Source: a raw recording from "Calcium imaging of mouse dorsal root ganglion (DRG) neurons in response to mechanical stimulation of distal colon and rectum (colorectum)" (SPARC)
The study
The authors image calcium in mouse dorsal root ganglia (DRG, T12 to S1) still connected to the colorectum ex vivo, to characterise how colorectal afferents respond to mechanical and chemical stimuli and where their cell bodies lie. VGLUT2-Cre mice crossed to floxed GCaMP6f express this calcium sensor (brighter when calcium rises) in VGLUT2 sensory neurons.

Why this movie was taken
It is one of many routine recordings made across ganglia and stimuli, not chosen for what it shows. It films the S1 ganglion of a 29.7-week female, saline group, in widefield. The stimulus, read from the file name, is probably graded colorectal distension (15 to 60 mmHg); onset times are not recorded. Only a small share of a ganglion's neurons serve the colon. Top: GCaMP6f fluorescence, reduced in size. Bottom: the same field aligned, each spot's rise over its baseline relative to its surroundings (black none, white 4%), lightly smoothed in space and time; it hides field-wide changes and can light up with movement, focus shifts or debris. Rings or crescents there are probably dust. 175 frames, about 35 s (timed from other recordings); one frame in 12 kept, so brief events can be missed. Scale not recorded.

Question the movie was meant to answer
Do any neurons in this ganglion change their calcium signal during the recording, and if so, which, when and how?

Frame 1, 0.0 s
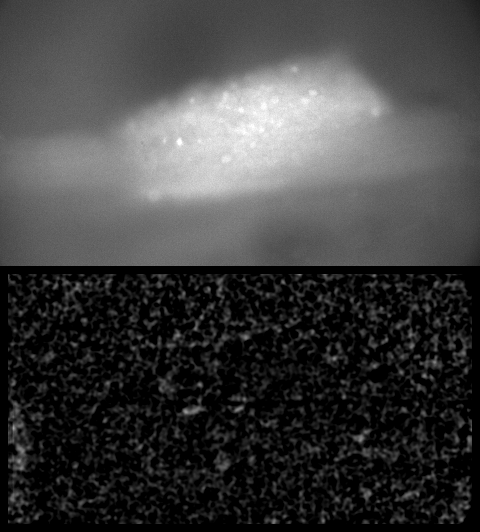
The S1 dorsal root ganglion packs the cell bodies of sensory neurons into a swelling between dimmer, strand-like tissue at either end, probably the spinal root and the peripheral nerve. Each neuron sends one axon branch to a peripheral target and another toward the spinal cord. In colorectal afferents, stretch of the gut wall opens mechanically gated channels in the endings. The resulting spikes travel up the axon, and those that invade the soma open voltage-gated calcium channels, so GCaMP6f brightens there. Spikes can pass on to the cord without strongly invading the soma, so a dim cell body is not proof of a silent axon. Distension, if that is the stimulus, should therefore recruit only the few neurons serving the colon.

At the start most of the ganglion appears to be at rest. Several dozen somata stand out from a diffuse glow of out-of-focus cells and neurites, and one toward one end is much the brightest; that may reflect high sensor expression, high resting calcium or poor health rather than firing. The change map is mostly noise. Its faint elongated patch beside that brightest cell could be slight tissue movement, and similar patches lie outside the ganglion, so I would not yet call any neuron active.

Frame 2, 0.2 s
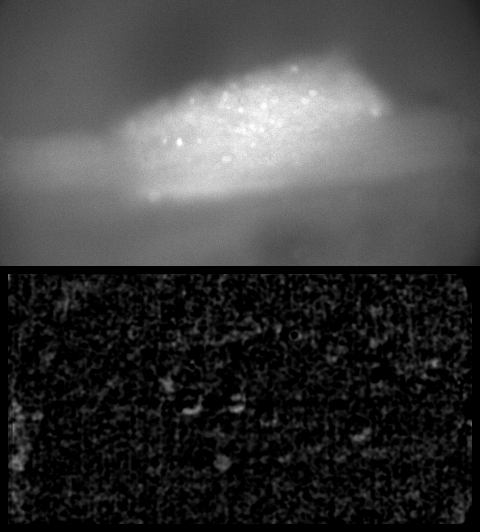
Most of the ganglion's neurons still appear to be at rest, but two faint patches may be neurons that are already active. One lies above the brightest soma, near the upper margin, and strengthens over this fifth of a second. The other is a broad, round, filled patch on the ganglion's lower edge, about twice the width of a sharply focused soma, as a neuron below the plane of focus would look. In this kind of preparation GCaMP6f can rise by about 3% within 0.2 s of a single spike (PMC6513768), so a neuron caught mid-burst could look like this. Both are near the noise and must develop or decay in place to count; debris remains possible.

The clearest patches are instead crescents beside the brightest soma and in the middle of the ganglion, with another in the dimmer tissue beyond it. Their arc shape makes dust likelier than tissue movement or firing. One soma near the upper margin shows a thin ring around a dark centre, the opposite of a somatic calcium rise; a slight focus or alignment difference fits better. The brightest neuron stays bright, consistent with a high steady sensor signal, although its centre is at the top of the recorded range and could hide a further rise.

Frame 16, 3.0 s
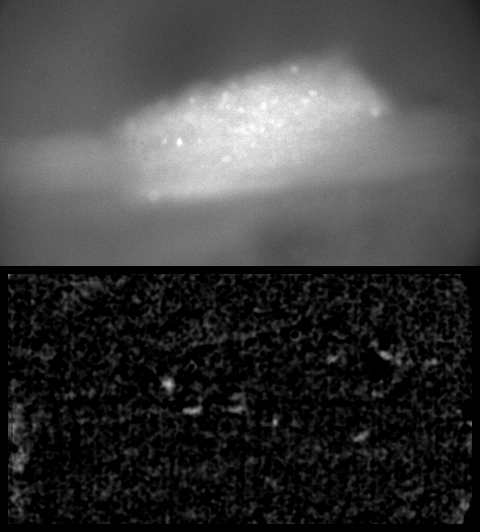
One neuron raises its calcium while most of the ganglion stays quiet. Above the brightest soma, near the upper margin, a faint patch strengthens into a compact, filled spot by about 1.2 s, peaks around 1.6 to 2.0 s and is still present, slightly weaker, at 3.0 s. The raw fluorescence there rises by about 4% over its surroundings, and the ganglion holds still throughout, so movement is an unlikely cause. That persistence suits repeated spikes that keep calcium entering faster than pumps and buffers remove it. No distinct cell body is obvious there at rest, and the spot is broader than a sharply focused soma, so it may be a deeper, slightly blurred neuron. With no stimulus record I cannot link it to distension.

The broad, round patch on the ganglion's lower edge peaks near 0.8 s, at under 2%, and has faded by about 1.4 s. It could be an out-of-focus neuron ending a burst, but debris would look similar, so I hold it as a weak candidate.

A small spot in the middle of the ganglion is just emerging at 3.0 s and needs to persist. A streak along the ganglion's far, slanting edge is brief and irregular; local flutter of that edge is likelier than a neuron. The crescents keep their shape and place, strengthening the dust reading.

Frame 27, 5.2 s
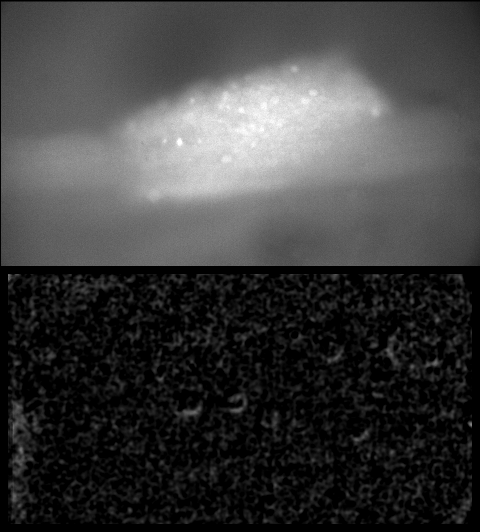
The neuron above the brightest soma now clears its calcium. Its filled spot weakens by 3.4 s, is faint from about 3.8 to 4.8 s and is gone at 5.2 s. In this preparation a soma's signal usually returns to baseline within 1 to 2 s of a spike (PMC6513768), so this fall of about two seconds suits a burst that slackens and stops while pumps and buffers remove calcium.

The small mid-ganglion spot persists, so a second neuron probably fired later: it peaks around 3.8 to 4.0 s, with the raw fluorescence up by about 3%, and fades by 5.2 s. No soma is distinct there at rest, but the spot is about as wide as the sharply focused somata, so its size fits a neuron. It lies on the rim of a faint arc that is probably dust, which makes me trust it less, although the arc stays still while the spot comes and goes.

The whole ganglion, steady until then, begins to shift at about 5.0 s, and the crescents change shape together. A pull from the attached colon, such as the start of distension, could do this, as could bath movement. Both transients began and were fading before it, so neither is a response to whatever moved the tissue. The other neurons show no convincing response.

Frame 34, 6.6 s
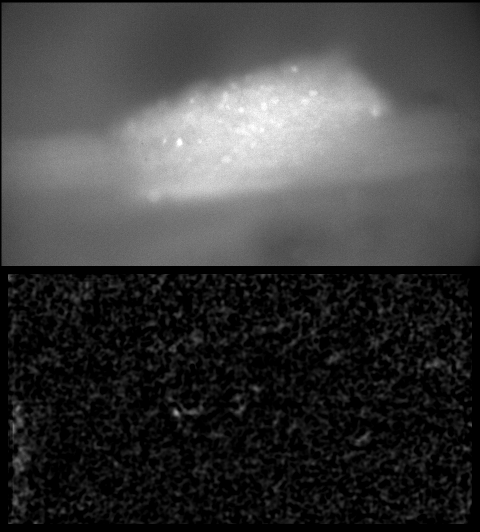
A neuron beside the brightest soma raises its calcium soon after the ganglion begins to shift. A compact, filled spot appears by 5.4 to 5.6 s, is strongest around 6.0 to 6.4 s and is slightly weaker at 6.6 s, with the raw fluorescence there up by about 3.5%. A spike burst would do this, with voltage-gated calcium entry outpacing clearance for about half a second. The spot is as wide as a sharply focused soma and sits against the lower edge of the brightest cell, so it probably belongs to a dimmer neighbour partly hidden by that cell's glare.

The tissue is moving too, so a false edge signal has to be considered: the ganglion has shifted by about a third of a soma width between 5.0 and 5.6 s. However, displacement of a bright cell should brighten one side and darken the other, and no matching dark edge appears. The spot also peaks and begins to weaken while the ganglion stays at its new position. If the colon is pulling on the ganglion, the half-second lag would fit an afferent excited by stretch, but one rise cannot show that.

The first neuron has not fired again, so its rise looks like a single transient. A speck mid-ganglion at 6.6 s is too brief to count.

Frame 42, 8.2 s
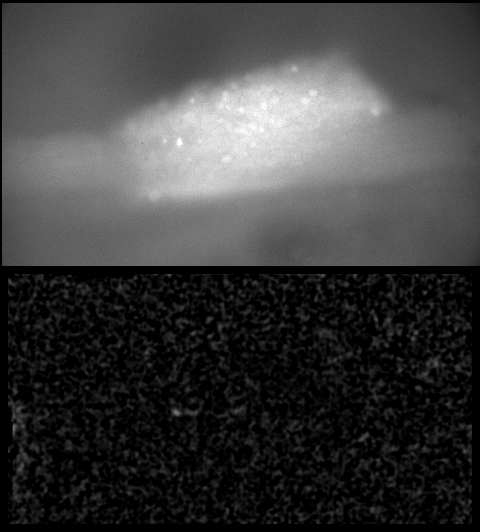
The neuron beside the brightest soma keeps firing, or fires again. Its spot dips around 6.8 s, swells to a second maximum around 7.2 to 7.4 s, when it is most compact, and then declines slowly to about two thirds of that by 8.2 s. Calcium that rises and falls in place like this suits a run of irregular spikes, each adding calcium before pumps and buffers have cleared the last. The spot stays filled and fixed to one place in the tissue, while the dust crescent beside it fades. Displacement alone would not make the signal wax and wane while the ganglion holds nearly the same position. The brightest soma itself cannot be judged, because its centre is at the top of the recorded range.

The ganglion remains displaced from its starting position and creeps a little further by about 8 s. If this is the colon being stretched, only this one neuron is visibly active with it.

The mid-ganglion speck is gone by 7.2 s, so it was probably noise. A diffuse patch around the upper margin at 7.2 to 7.4 s is too brief and irregular to suggest firing. There is still no sign of several afferents being recruited together.

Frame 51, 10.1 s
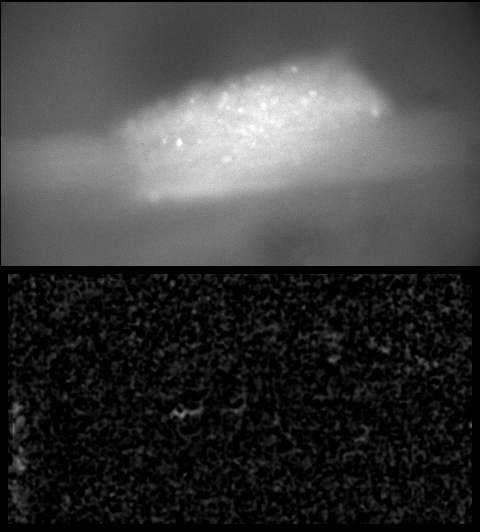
The neuron beside the brightest soma fires a further burst. Its spot weakens to near noise by 8.9 to 9.1 s, then sharpens at 9.3 s and is strongest at 9.5 to 9.7 s, with the raw fluorescence again up by 3 to 4%. The ganglion barely moves between the fall and the new rise, so renewed calcium entry explains this better than displacement. By 10.1 s the spot is dimmer and merges with the dust crescent into a broken outline; that happens just as the tissue shifts part of the way back, so the outline is probably dust and edge residue added to a fading calcium signal.

The ganglion has now been displaced for almost exactly five seconds, from about 5.0 to 10.0 s, and this neuron has been active for most of that time. In this laboratory's published protocol each pressure step lasts 5 s (PMC6513768), so a distension step pulling on the ganglion is a reasonable guess for the movement, and a stretch response for the neuron.

A faint patch near the ganglion's upper, pointed end from about 8.4 s is broader than a soma, breaks into specks at 10.1 s and lies where a crescent sat before, so dust or focus is likelier than a deep neuron. The first candidate stays quiet.

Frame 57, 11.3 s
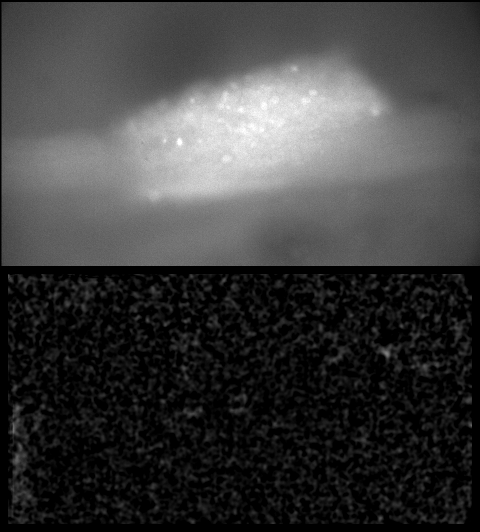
The neuron beside the brightest soma clears its calcium and falls silent. Its signal is down to about half its peak at 10.1 s, is faint at 10.5 s and is essentially gone by 10.7 to 11.1 s. The ganglion stays at one position throughout this fall, so the decay is not the cell slipping back; pumps and buffers removing calcium, and the sensor releasing it, fit within about a second. The activity therefore ended within a second of the ganglion's partial return at about 10.0 s, much as it had begun within half a second of the first shift. That match is suggestive of an afferent driven by whatever moved the tissue, but a single pairing could be chance.

A compact patch brightens at 11.3 s along the slanting edge at the ganglion's pointed end. It grows where faint specks have come and gone, apparently at or just beyond the tissue boundary and with no matching soma, so I read it as edge movement unless it persists as a filled spot. The crescents weaken by 11.3 s. The first candidate remains quiet, and I see no convincing calcium rise elsewhere.

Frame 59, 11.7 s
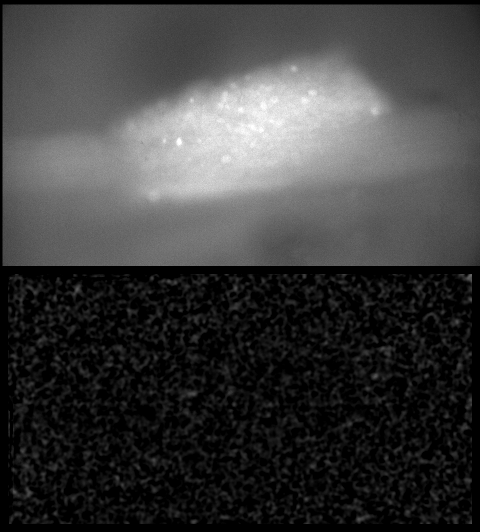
The ganglion is pulled again, but no neuron answers within this 0.4 s. At 11.5 s the whole tissue jumps in a single step to about twice its previous displacement from where it lay at the start. It is therefore moving away from its initial position, not drifting back. A jump of this speed, about 1.5 s after the last partial return, fits a second step of distension tugging on the ganglion better than slow drift, though nothing here records pressure. GCaMP6f in this preparation can rise within 0.2 s of a spike, so an afferent firing at once could already have begun to show; a slower one could still follow.

The patch on the slanting edge is still there at 11.5 s and gone by 11.7 s. Its place just outside the tissue, with no matching cell body, makes edge movement the better reading. The dust crescents disappear with the jump, as they should when tissue moves relative to the optics.

A very faint spot at 11.7 s seems to coincide with the bright soma at the lower corner of the pointed end. It arrives with the jump, so displacement is likelier than firing. The first candidate and the neuron beside the brightest soma are both quiet.

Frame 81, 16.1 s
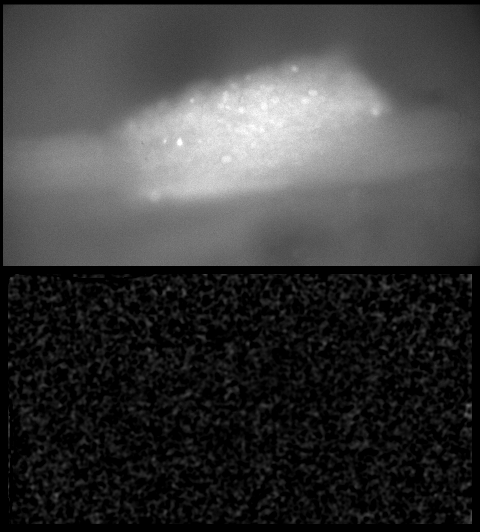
The ganglion's neurons stay at rest through these 4.4 s, although the tissue is held in its displaced position the whole time. If this second shift is a step of distension, it recruits no visible soma: the neuron beside the brightest soma, active during the first shift, shows no rise, and the first candidate has not fired again. That weakens the idea that the first shift drove that neuron, unless it adapts or its threshold varies from step to step. Afferents may also have fired without their spikes strongly invading the soma, or lie outside this plane of focus, and steady firing already included in the baseline would be missed.

The bright soma at the lower corner of the pointed end keeps a very faint spot through 12.5 and 13.1 s before losing it by 13.9 s. It appeared with the jump at 11.5 s, barely exceeds the flicker and sits at the tissue edge, where slight movement gives false rises, so displacement explains it at least as well as a few spikes.

From 13.9 s no soma stands out.

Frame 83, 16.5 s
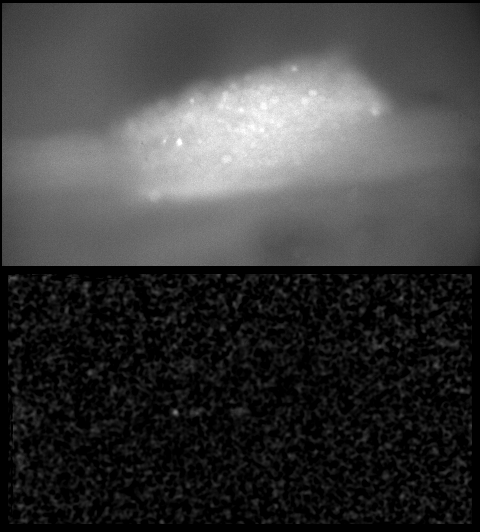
The neuron beside the brightest soma begins to raise its calcium again. A faint point appears there at 16.3 s and strengthens into a small, compact spot by 16.5 s, at the same place in the tissue as its earlier activity. A spike burst can raise GCaMP6f this fast. The raw fluorescence has already risen by about 1.5% at 16.3 s, one frame before the ganglion moves, so displacement cannot be what started it. The spot is as wide as a sharply focused soma and lies just off the brightest cell, which again fits a dimmer neighbour rather than one edge of that cell.

At 16.5 s the whole ganglion begins to move part of the way back, about five seconds after it was displaced. That repeats the duration of the first displacement and makes a timed stimulus, probably a second step of distension being released, a better explanation than random bath movement. The neuron's rise begins at the end of this period rather than at its start, so it looks spontaneous or linked to release rather than to stretch itself.

The first candidate remains quiet, and no other soma shows a convincing calcium rise.

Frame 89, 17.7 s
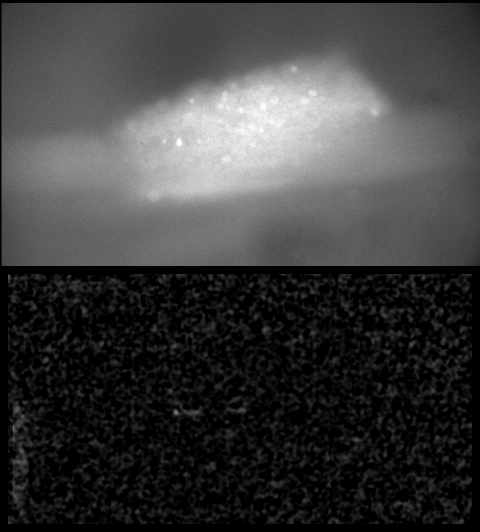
The neuron beside the brightest soma completes its strongest transient so far. Its spot grows from 16.5 s, is strongest around 17.1 to 17.3 s, with the raw fluorescence up by about 4%, and then weakens clearly by 17.7 s. A short burst followed by calcium clearance fits this rise and fall of about half a second each. The dust crescents return as the spot grows, because the tissue has moved part of the way back, but the spot decays while the ganglion stays near one position. It is also a filled, soma-sized signal with no dark counterpart, so a neighbour of the brightest cell is likelier than displacement of that cell.

This burst falls between two displacements of the ganglion, when the colon would probably be relaxing if distension is the cause. It therefore argues against a simple stretch response in this neuron.

A faint trace below the large, pale mid-ganglion soma appears by about 17.3 s and must strengthen to count. A diffuse band at the field's edge, well away from the ganglion, is unlikely to be neuronal. The first candidate stays quiet, and no group of afferents is recruited.

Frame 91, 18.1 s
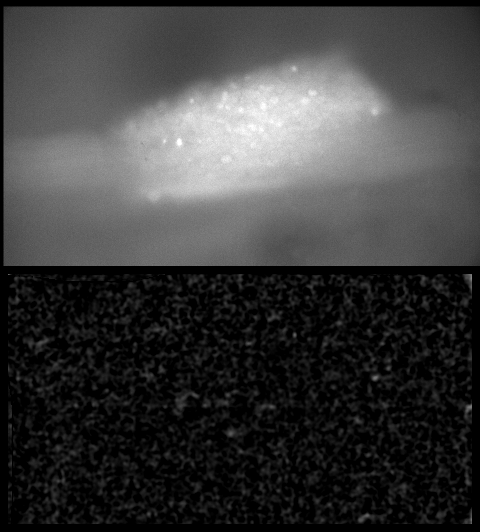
One neuron clears its calcium as another begins to respond, and the ganglion is pulled a third time. The neuron beside the brightest soma falls to near baseline by 17.9 s, before the tissue moves, so its signal ends by clearance. At 18.1 s the whole ganglion jumps in a single step, further than in either earlier displacement, and a diffuse arc beside the brightest soma is the dust crescent reappearing from its other side.

A patch just below the large, pale mid-ganglion soma is faint at 17.9 s and stronger at 18.1 s, with the raw fluorescence up by 1 to 2%. It was already emerging before the jump, so a neuron starting a transient is plausible. The patch is separate from the pale soma, about one soma width away, and probably belongs to a smaller or deeper neighbour; it must persist to count.

A point on the bright soma at the pointed end's lower corner and a tiny speck on another near the upper margin coincide with real cell bodies. They appear with the jump, along with patches outside the ganglion where no sensory somata should lie, so displacement explains them better than recruitment.

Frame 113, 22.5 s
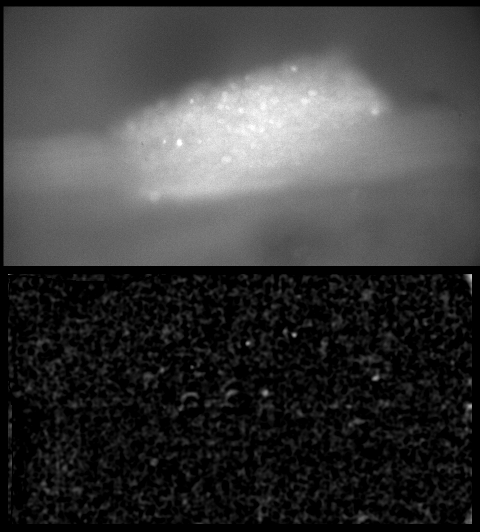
Three neurons raise their calcium while the ganglion is held in its third and larger displacement, the broadest activity so far. A mid-ganglion neuron is silent until about 18.7 s, half a second after the jump, then gives a compact, filled spot that peaks at 19.7 s, weakens by 20.3 s, is almost lost by 20.7 to 21.1 s and returns from 21.5 to 22.5 s. The raw fluorescence at this spot rises by more than 5%, then by 3 to 4%; in this preparation a single spike gives about 3% or more (PMC6513768), so a few spikes each time would suffice. The patch below the large, pale soma climbs slowly to a peak near 20.5 s, up by almost 3%, and is gone by 21.7 s, suiting steady low-rate spiking. The neuron beside the brightest soma fires weakly near 19.5 s and more strongly from 21.1 to 21.9 s.

The ganglion stays in one place from 18.1 to 22.5 s, so these separate rises and falls are not displacement. Points on two upper-margin somata and the pointed-end soma stay nearly steady instead, as a fixed shift would make them.

If the displacement reports distension, the mid-ganglion neuron fits a high-threshold afferent: silent during the first two pulls and active in the third. The other two began or fired outside it, so their link is weaker.

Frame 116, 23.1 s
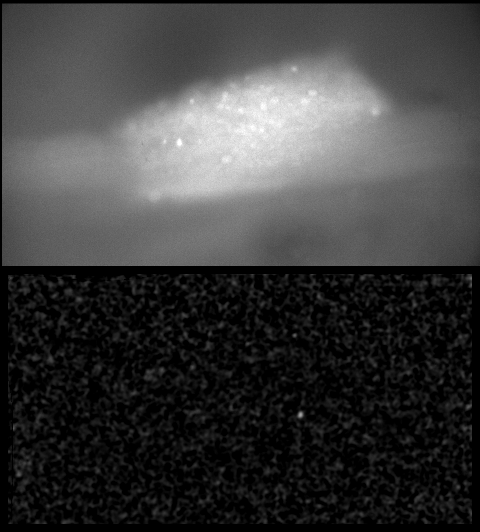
A different neuron, in the lower half of the ganglion between its middle and the pointed end, starts a calcium transient. Its spot is faint from 22.5 to 22.9 s and compact, filled and clearly the strongest signal by 23.1 s, with the raw fluorescence up by about 3%, a rise fast enough for voltage-gated calcium entry during one or a few spikes. It grows just as the dust crescents and the soma-edge signals fade, so it does not follow the displacement pattern. No soma is distinct there at rest, so it may be dim or deeper, and it needs to persist and decay in place.

The ganglion moves most of the way back between 22.9 and 23.1 s, about five seconds after its third jump. The mid-ganglion neuron ends its second, weaker rise at the same time: it dims by 22.7 s, before the tissue moves, and is lost by 22.9 to 23.1 s, which favours calcium clearance. The lower-half neuron thus begins as the pull ends, so a response to release or spontaneous firing is likelier than a response to stretch.

The points on the upper-margin and pointed-end somata fade along with the crescents, leaving only a trace on one upper-margin cell, which strengthens the displacement reading for them.

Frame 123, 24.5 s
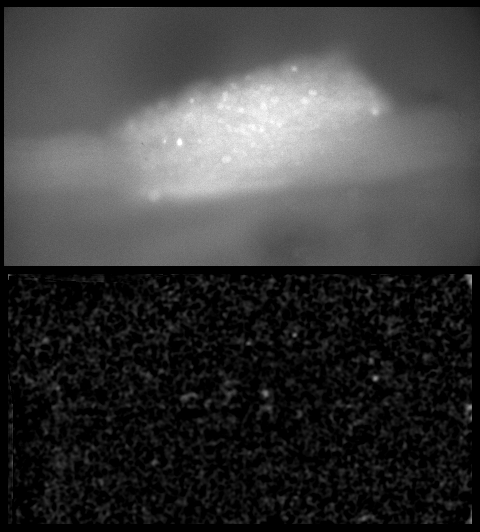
The neuron in the lower half of the ganglion completes a brief calcium transient. Its compact spot peaks from 23.1 to 23.5 s, with the raw fluorescence up by about 4%, weakens by 23.7 s, is faint at 24.1 to 24.3 s and is close to baseline by 24.5 s. One or a few spikes followed by pumps and buffers clearing calcium would fit, and the decay in place while the tissue is still supports a real neuron.

As it fades, the mid-ganglion neuron fires again: its spot jumps up at 24.1 s, by about 3.5% in a single frame, at the same place in the tissue as its earlier transients, and persists to 24.5 s. A jump that sharp is the size expected for a single spike in this preparation (PMC6513768). It begins about 0.4 s before the ganglion moves, so it cannot be a response to that movement.

At 24.5 s the ganglion jumps a fourth time, further than before. The points on the upper-margin and pointed-end somata return only then, with the crescents, again favouring displacement. The lower-half neuron has acted alone, and the mid-ganglion neuron's firing before the pull shows that at least some of its spikes need no stretch.

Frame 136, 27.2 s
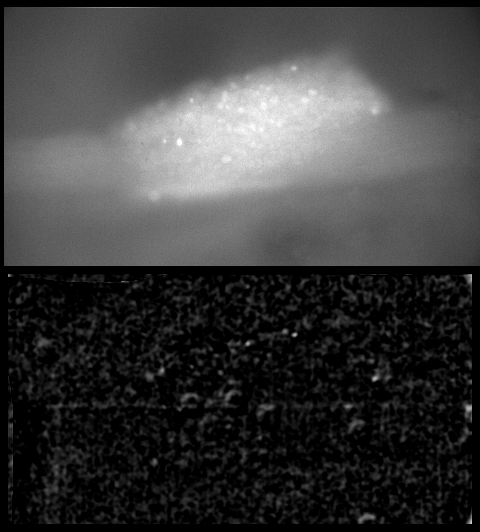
Two neurons fire in brief bursts while the ganglion is held in its fourth and furthest displacement. The mid-ganglion neuron's compact spot is strongest at 24.7 to 24.9 s, faint by 25.4 s and lost soon after, then returns more weakly at 26.2 to 26.6 s and fades again by 27.0 s. The lower-half neuron, nearly dark at 24.5 s, brightens again from 24.9 s, peaks near 25.2 s with the raw fluorescence up by about 2.5%, and is gone by about 26.0 s. The tissue stays in one place throughout, so displacement cannot make either signal rise and fall; calcium entry during one or a few spikes, cleared within about a second, fits both.

If the fourth displacement is a strong step of distension, repeated small transients in the mid-ganglion neuron suit an afferent that fires sparsely. Colorectal afferents near threshold give only a few spikes over seconds of stimulus (PMC6513768). Spontaneous firing remains possible, since it also fired just before this pull.

The points on the upper-margin and pointed-end somata stay nearly steady along with the crescents. A pair of spots near the upper margin and a faint one on the round soma at the lower edge behave similarly, so I read these as the lasting shift of the tissue. The neuron beside the brightest soma shows no rise.

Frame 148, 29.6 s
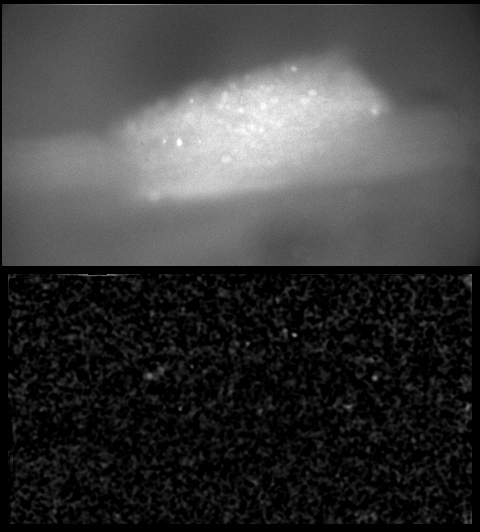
The mid-ganglion neuron fires once more before the ganglion is released. Its spot reappears at 28.4 s, peaks near 28.6 s with the raw fluorescence up by about 2%, and fades by 29.2 s, again while the tissue stays in one place. Its rises have grown smaller through this displacement, which suits an adapting afferent or a slowing spontaneous rhythm. At about 29.6 s the ganglion moves most of the way back, five seconds after its fourth jump, and this neuron is silent.

A neuron near the upper margin, above and to one side of the brightest soma, may also be raising its calcium modestly. Of the paired spots there, the one farther from mid-ganglion strengthens from about 28.4 to 29.4 s beyond its steady level, and is still a compact patch at 29.6 s, after the dust crescents have vanished. Much of its signal follows the tissue shift and no clear soma brightens, so it is only a weak candidate. It lies about two soma widths from where the first candidate fired, even allowing for that cell's breadth, so it is probably a different cell.

Its partner stays nearly steady, then dims as the field shifts. The points on the upper-margin, pointed-end and lower-edge somata weaken or vanish then too, so displacement still explains these.

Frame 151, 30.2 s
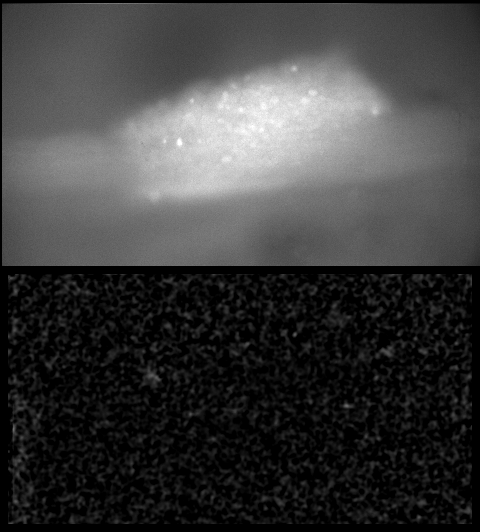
The weak candidate near the upper margin may be starting to clear its calcium. Its spot is compact at 29.6 s, dimmer by 29.8 s, and a ragged, broader patch by 30.0 to 30.2 s. After a few spikes, pumps and buffers would dim a soma gradually like this, but the signal should keep the cell's shape. The loss of a clear outline, just after the ganglion has moved back, makes a focus change or edge movement about as likely, so I trust this cell less than before.

Its partner fades by 30.2 s. The point on the pointed-end soma is lost by 30.0 s, while the upper-margin one leaves only a trace, as expected once the displacement has ended. Diffuse patches along the slanting edge at 30.2 s suggest that this edge is still moving a little.

A faint spot toward the pointed end persists in the lower half, but it lies well away from the neuron that fired at 23 and 25 s, which is dark. It was already faintly visible while the tissue was displaced and has not changed, so it is no sign of firing. The mid-ganglion neuron and the one beside the brightest soma are also quiet, and no group of afferents is recruited.

